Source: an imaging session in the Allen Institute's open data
# A burst, a hush and a standing picture: inhibition in the visual cortex of a novice mouse

A picture that never moves might be expected to fade from the visual cortex. Among the inhibitory neurons of this mouse it did not. When one pattern of stripes replaced another, most cells gave a brief burst, much the same whichever picture had appeared. The population then sank below its previous level for several seconds. Alongside that hush ran a lasting pattern of activity that identified the picture, down to which stripes were black and which were white. It was undiminished after 20 seconds, and it continued after the mouse had given up its task.

The same cells followed the animal's own restlessness more strongly still. During fidgets that barely turned the running wheel, their activity rose twice as much as when the whole picture was replaced.

## The cells and the task

Inhibitory interneurons release GABA and control when, and how strongly, the surrounding pyramidal cells fire. Parvalbumin (PV) cells mainly inhibit cell bodies, somatostatin (SST) cells inhibit dendrites, VIP cells inhibit other interneurons, and neurogliaform cells spread slow inhibition through the top layers.

In this six-month-old male mouse, inhibitory cells of all classes were targeted with the calcium indicator jGCaMP8s, without any mark to tell the classes apart. For one hour, 719 cells were imaged in primary visual cortex at eight depths from 44 to 308 µm, roughly layer 1 to the bottom of layer 2/3. Response sizes below are percentages of baseline fluorescence, an indirect measure of firing.

The mouse was at the first stage of change-detection training in which water has to be earned (Groblewski et al., 2020). A stationary grating filled the screen, with no blank intervals. It turned by 90 degrees 329 times, typically after nine seconds and once after 55. A lick within a second earned water, and early licks postponed the change. There were four pictures, taken from their listed angles and the published protocol to be horizontal stripes, vertical stripes, and each of these with black and white exchanged. Horizontal and vertical always alternated, but either version could appear.

The mouse worked from about minute 5 to minute 26. It answered 53 of 101 changes, where its habit of licking unprompted would have caught about 21%. Afterwards it answered 4 of 193. Most changes therefore passed without a lick or a reward, which leaves the visual response in plain view.

## 1. A change sets off a brief, nearly indiscriminate burst

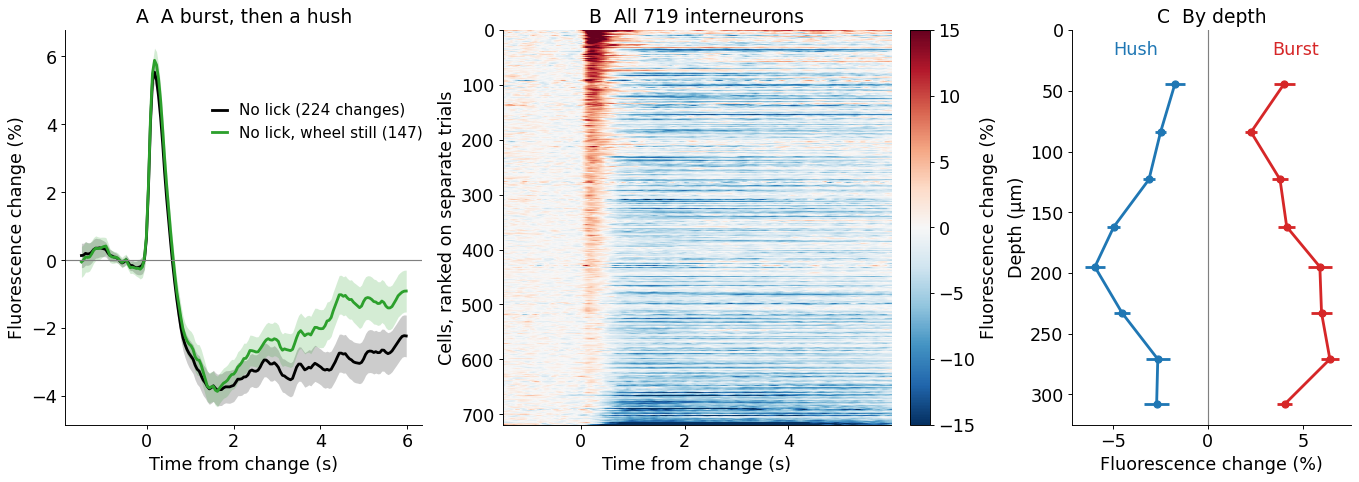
*Responses to changes that drew no lick and no water. Error bands and error bars in all figures are standard errors.*

A change excited 73% of the interneurons. Their average signal, taken over all cells, was halfway up in about 0.06 seconds, peaked at 5.5% after 0.2 seconds and was back at its starting level by 0.6 seconds. The burst was most widespread low in layer 2/3, involving 93% of cells at 271 µm against 55% at 84 µm, although the share rose again to 72% in layer 1.

Almost every bursting cell rose for both orientations, and fewer than one cell in ten had a burst that differed reliably among the four pictures. Pooled across the population, the burst identified the picture on 63% of held-out trials. Because the orientations alternated, activity just before the change already scored about 50%. The burst did add something: it told the two horizontal gratings apart on about 85% of trials and the two vertical ones on about 65%.

Such a broad response is what feedforward inhibition would produce. Many interneurons pool input from excitatory cells with different preferences, so any large change recruits them. The greater share at depth would fit with nearness to the input from layer 4.

## 2. The burst is followed by seconds of reduced activity

The larger part of the response, in duration, was a decrease. Between 1 and 2.5 seconds after a change, 71% of cells were less active than before it and only 5% were more active. The population bottomed out at −3.8% after 1.6 seconds and was still recovering at five seconds. The hush was deepest in the middle of layer 2/3, where activity before the change was also highest. It reached −6.0% at 195 µm, compared with −1.7% at 44 µm and −2.7% at 308 µm.

Because the task waits for a pause in licking, the hush could have been the fading tail of an earlier movement. That does not explain it. On 107 changes with no lick for ten seconds and no wheel movement for six, activity still fell by 2.6%.

The hush did depend on there being activity to remove. When the population started high, it fell by 6.8% after a change, against 2.8% from the same level without one. When it started low, a change only held back its usual upward drift. The moments before changes were also somewhat more active than other waiting periods. Measured against those other periods, the hush is nearer 1 to 2%.

Two mechanisms are plausible. Some interneurons may inhibit the rest: VIP cells are known to be suppressed by high-contrast gratings, which drive SST cells (Millman et al., 2020). The few cells that stayed up during the hush are candidates for that role. Alternatively, the local excitatory cells may go quiet after their own burst and withdraw drive from everything around them. Excitatory cells were not recorded, so less interneuron activity need not mean that pyramidal cells fired more.

## 3. A lasting pattern reports where the stripes lie

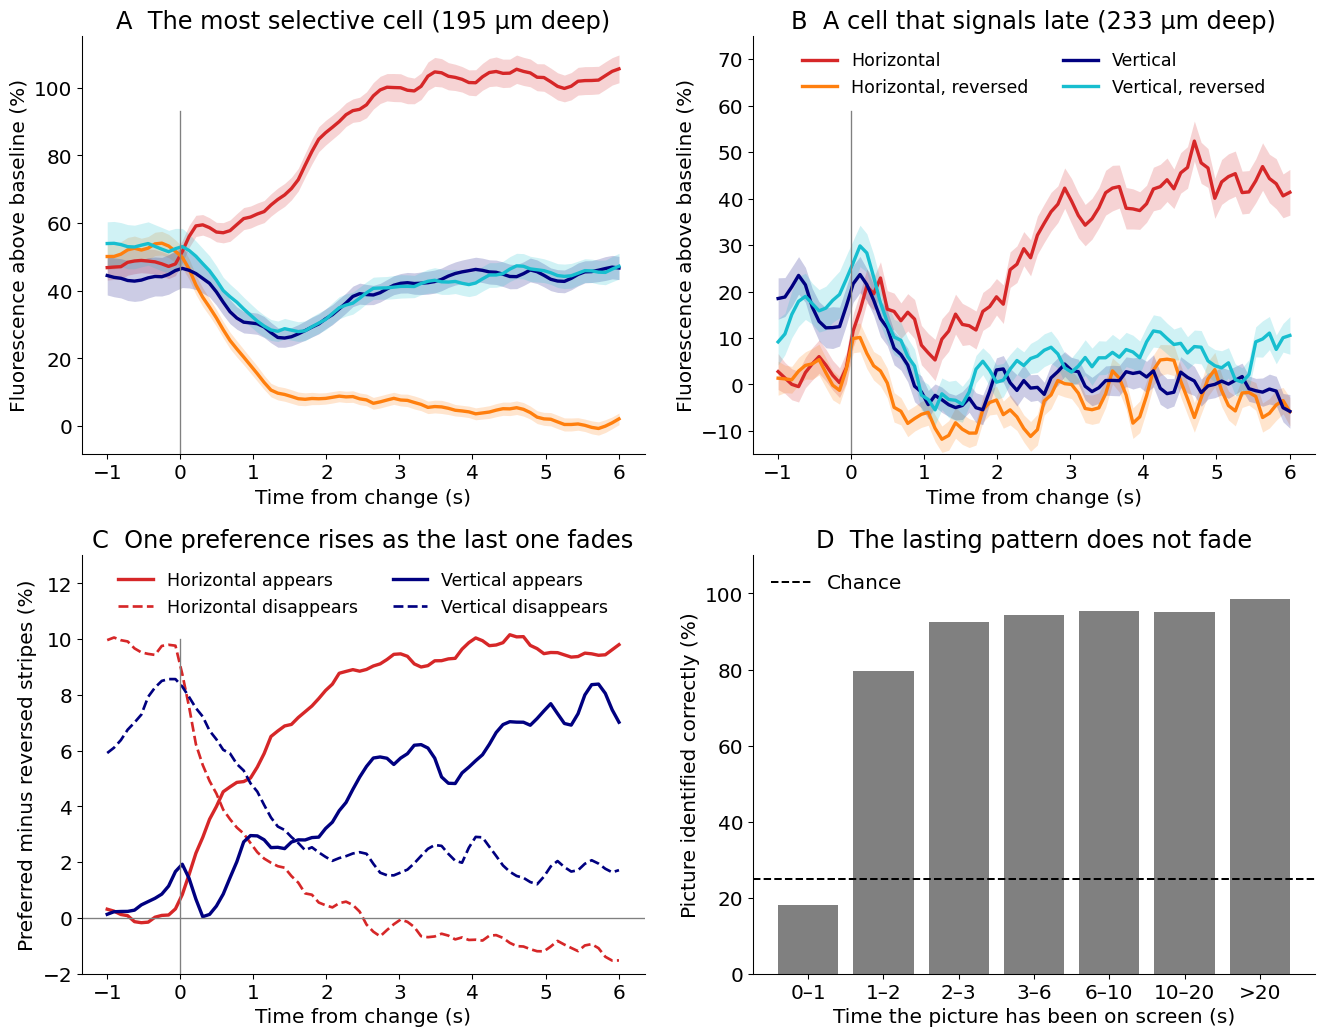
*A and B show two unusually selective cells. C and D use trials separate from those that defined the preferences. D reads out the settled pattern, which in the first second still reflects the previous picture.*

Between two and six seconds after a change, 54% of cells distinguished among the four pictures. Longer averaging helps here, since a glimpse as brief as the burst revealed only 18%. The surprise is what they distinguished. Only 22% separated horizontal from vertical, whereas 42% separated a grating from its own black-for-white reversal: 28% for the horizontal pair and 20% for the vertical, with some doing both. With the reversal labels shuffled, typically no cell did. A cell that pooled inputs over all stripe positions should be blind to this difference.

Most preferences were modest, but a few were extreme. One cell at 195 µm settled at 101% above baseline for one horizontal grating and 5% for its reversal. It sat at 43% for both vertical gratings. It behaved like a light meter aimed at one patch of the screen.

The two pairs settled at different speeds. Among cells selective for the horizontal pair, the gap between the preferred grating and its reversal grew from 2.3% during the burst to 9.7% at four to six seconds. It was halfway up in about 0.8 seconds, and halfway down 0.5 seconds after the grating left. Much of this lag is probably the sluggishness of calcium, because firing estimated from the signal showed the full preference within 0.4 seconds. The vertical preference was slower by either measure, taking about two seconds to reach half of its eventual 7%.

Once established, the pattern held. The population identified the picture on 94% of held-out trials. It was right 98% of the time beyond 20 seconds, in the 17 presentations that lasted so long, and 96% when the wheel had been still for several seconds. Preferences agreed between the early and late parts of the session, with correlations of 0.75 for the horizontal pair and about 0.5 for the vertical pair.

Neighbouring cells often preferred opposite versions of the horizontal grating, which argues against stray light from the screen. The vertical preference was more communal. Of the cells that had one, 87% favoured the same version, and they were nearly three times as common in one half of the imaged area as in the other. That would fit a stripe falling on one part of the cortical map of the screen.

A plausible source is sustained input from light-preferring and dark-preferring pathways, sampled unevenly by each interneuron. The slow growth of the vertical preference has a possible precedent, since PV and VIP cells can become more responsive over seconds of viewing a drifting grating (Heintz et al., 2022).

Another detail suggests that the pattern is tied to position on the retina. The two horizontal gratings were identified almost perfectly whether or not the mouse moved. Accuracy for the vertical ones fell from 92% at rest to 83% during movement. Head-fixed mice shift their eyes mostly sideways, along with attempted head turns (Zahler et al., 2021). That would displace vertical stripes and leave horizontal ones in place. Eye position was not available, so this explanation is a guess.

## 4. Tiny movements recruit the cells that a change suppresses most

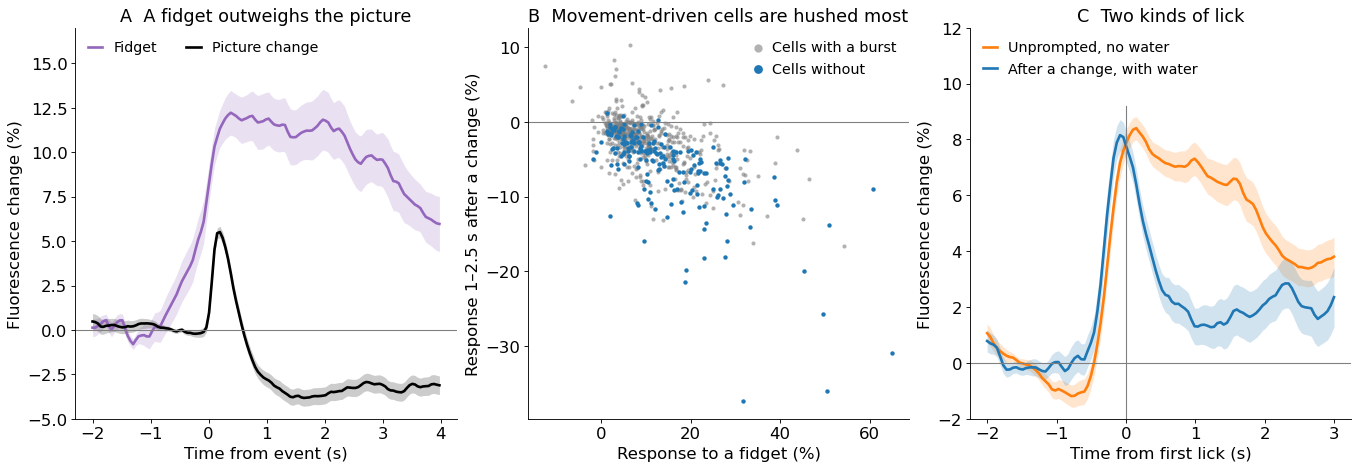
*Population responses to movements and licks. Each dot in B is one cell.*

This mouse hardly ran: its speed, averaged over a second, exceeded 5 cm per second for about six seconds of the hour. It fidgeted instead. In 34 isolated fidgets without licking, most of them after it had quit, the wheel travelled a median of 0.7 cm in the first second and a half. These fidgets excited 89% of the interneurons and suppressed one cell. The population rose by 12%, and about two-thirds of that rise came before the wheel clearly moved. It was still 9% up three seconds later, largely because most fidgets carried on. After the brief ones it had fallen to about 3% by then.

About a minute of more vigorous stepping and rocking excited 91% of cells and suppressed six. Individual cells differed greatly. The median cell rose by 16%, while the top twentieth rose by more than 76%. Movement of the brain under the microscope should brighten some cells and dim others, so it is a poor explanation for so one-sided an effect.

The more a cell was excited by fidgets, the deeper its hush after a change. The correlation was −0.57, or −0.38 after allowing for some cells simply having larger signals. Movement and a new picture thus push many of the same cells in opposite directions.

Running is known to excite PV, SST and VIP cells during visual stimulation (Pakan et al., 2016). The state dependence of interneuron subtypes also follows their expression of acetylcholine receptors (Bugeon et al., 2022). Here very little movement was needed and the cells led the wheel, so the fidget probably marks a surge of arousal. Part of the response could be visual, because an eye movement sweeps the stripes across the retina.

## 5. Cells without a burst are far from silent

By the usual test of excitation at stimulus onset, 192 cells would be called unresponsive. Yet 174 of them were suppressed after a change. The group started from a higher level than the bursting cells and its hush was much deeper, at −6.3% against −2.5%. They also responded more to vigorous movement, with a median rise of 32% against 13%. They made up 45% of cells at 84 µm and 7% at 271 µm, and they were no dimmer than the rest.

Only 11 of the 719 cells showed no burst, no later change and no picture preference. All 11 were modulated by movement or licking.

A superficial cell that is excited by movement and suppressed by a strong grating fits the published description of VIP cells. That identity is a guess, and these cells form one end of a continuum with no sharp boundary.

## 6. Interneurons stir before a lick and settle sooner after a rewarded one

The mouse began 144 isolated bouts of licking with no change to prompt them. Interneuron activity started to climb about half a second before the tongue reached the spout and had completed 92% of its rise by contact. In all, 82% of cells were already elevated before the lick.

This need not be a plan to lick. The wheel began to stir at about the same time, and the cells recruited were the same ones that fidgets recruited, with a correlation of 0.93. The rise looks like a general signal that the animal is starting to act.

A successful lick was followed by less lasting activity than a fruitless one. During the working period, activity 0.5 to 2.5 seconds after an unprompted lick was up by 5.9%. After a rewarded lick it was up by only 1.9%, although the mouse moved the wheel about as much and licked nearly three times as often. Rewarded licks gave the smaller response in over 200 cells and the larger in 14.

The hush may account for part of this, because every rewarded lick followed a change. Adding the response to an ignored change to the response to an unprompted lick predicts 2.3%. The sum also predicts individual cells, with a correlation of 0.72, compared with 0.34 for the lick response alone. But rewarded trials began from low activity, where the hush is weak. From that starting level the sum predicts at least 3.5%, about twice what was seen.

Reward is known to excite VIP cells across the cortex (Szadai et al., 2022), but no widespread extra excitation appeared in this mixed population. The change may cancel the activity that comes with the lick, or drinking may be calming. Water never arrived without a change, so its own effect cannot be isolated.

## 7. Quiet precedes detection, and the visual response outlasts the work

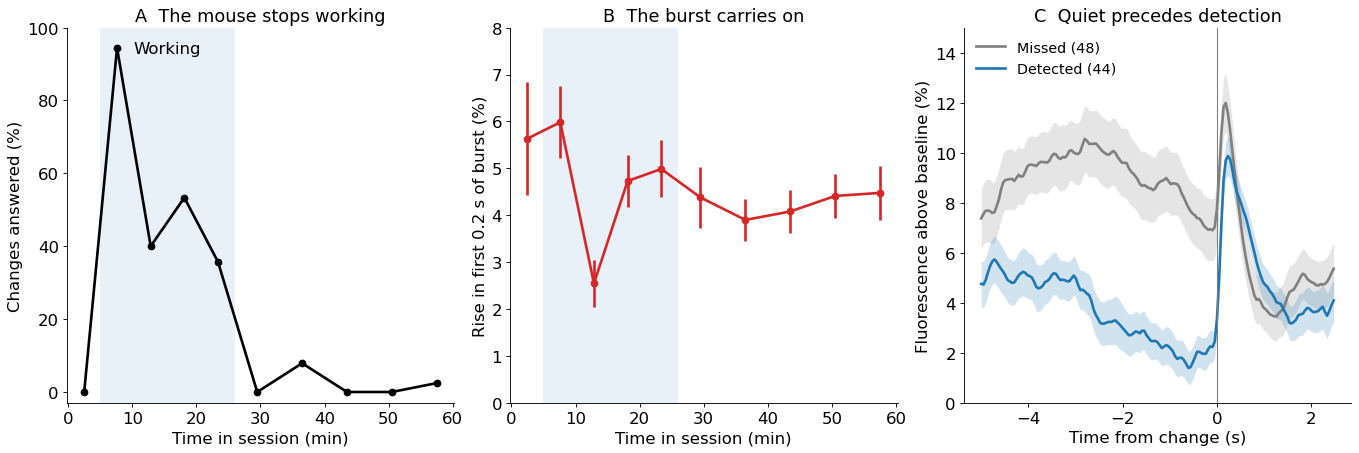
*Behaviour and the visual burst across the hour, with the working period shaded, and activity around changes during that period. C omits nine licks that came too early to be reactions.*

While the mouse was working, its interneurons were quieter before the changes it detected. Between 2 and 0.5 seconds beforehand, activity stood at 2.3% ahead of detections and 8.7% ahead of misses. The mouse caught 22 of 31 changes that arrived in the quietest third of trials, and 6 of 31 in the most active third. The difference remained when the wheel was still. Quiet did not predict unprompted licks, so it was more than a readiness to lick.

It is tempting to conclude that inhibition masks the change, but the evidence falls short. Misses also tended to follow movement and unrewarded trials, and to come later in the session. Whether interneuron activity remained a reliable predictor depended on which trial differences were taken into account. The safer reading is that it reports a restless state in which this novice performed badly.

Quitting was a different kind of failure. The first 0.2 seconds of the burst measured 4.5% while the mouse worked and 4.3% after it stopped. Much the same cells took part, with a correlation of 0.87. The lasting pattern identified the picture 92% of the time during work and about 95% afterwards. Quiet no longer helped: none of the 38 late changes that arrived in a quiet state was answered.

The mouse was still responsive, licking within 0.65 seconds for 16 of the 18 free drops given in that period. Its visual interneurons kept registering the changes, so the loss of performance probably arose beyond them. Waning motivation is a reasonable guess, since it had received nearly 0.6 ml of water by the time it quit.

## How far this reaches

These findings come from one hour in one mouse, with one field of view at each depth. Cells that overlapped across planes showed no sign of being the same cell counted twice.

The exact fractions depend on how much glow is removed from surrounding fibres, which also carry the burst, the hush and the picture. Under a deliberately severe correction, 47% of cells still burst, 55% were still hushed and 62% still responded to fidgets. The share that distinguished reversed stripes did not fall, at 46%. Counting only the sharp calcium events used to estimate firing, 22% of cells burst and 47% were hushed.

Later training stages flash the pictures for a quarter of a second at a time. The hush and the standing pattern both last for many times longer than that, so they reveal a side of cortical inhibition that those brief flashes would probably hide.

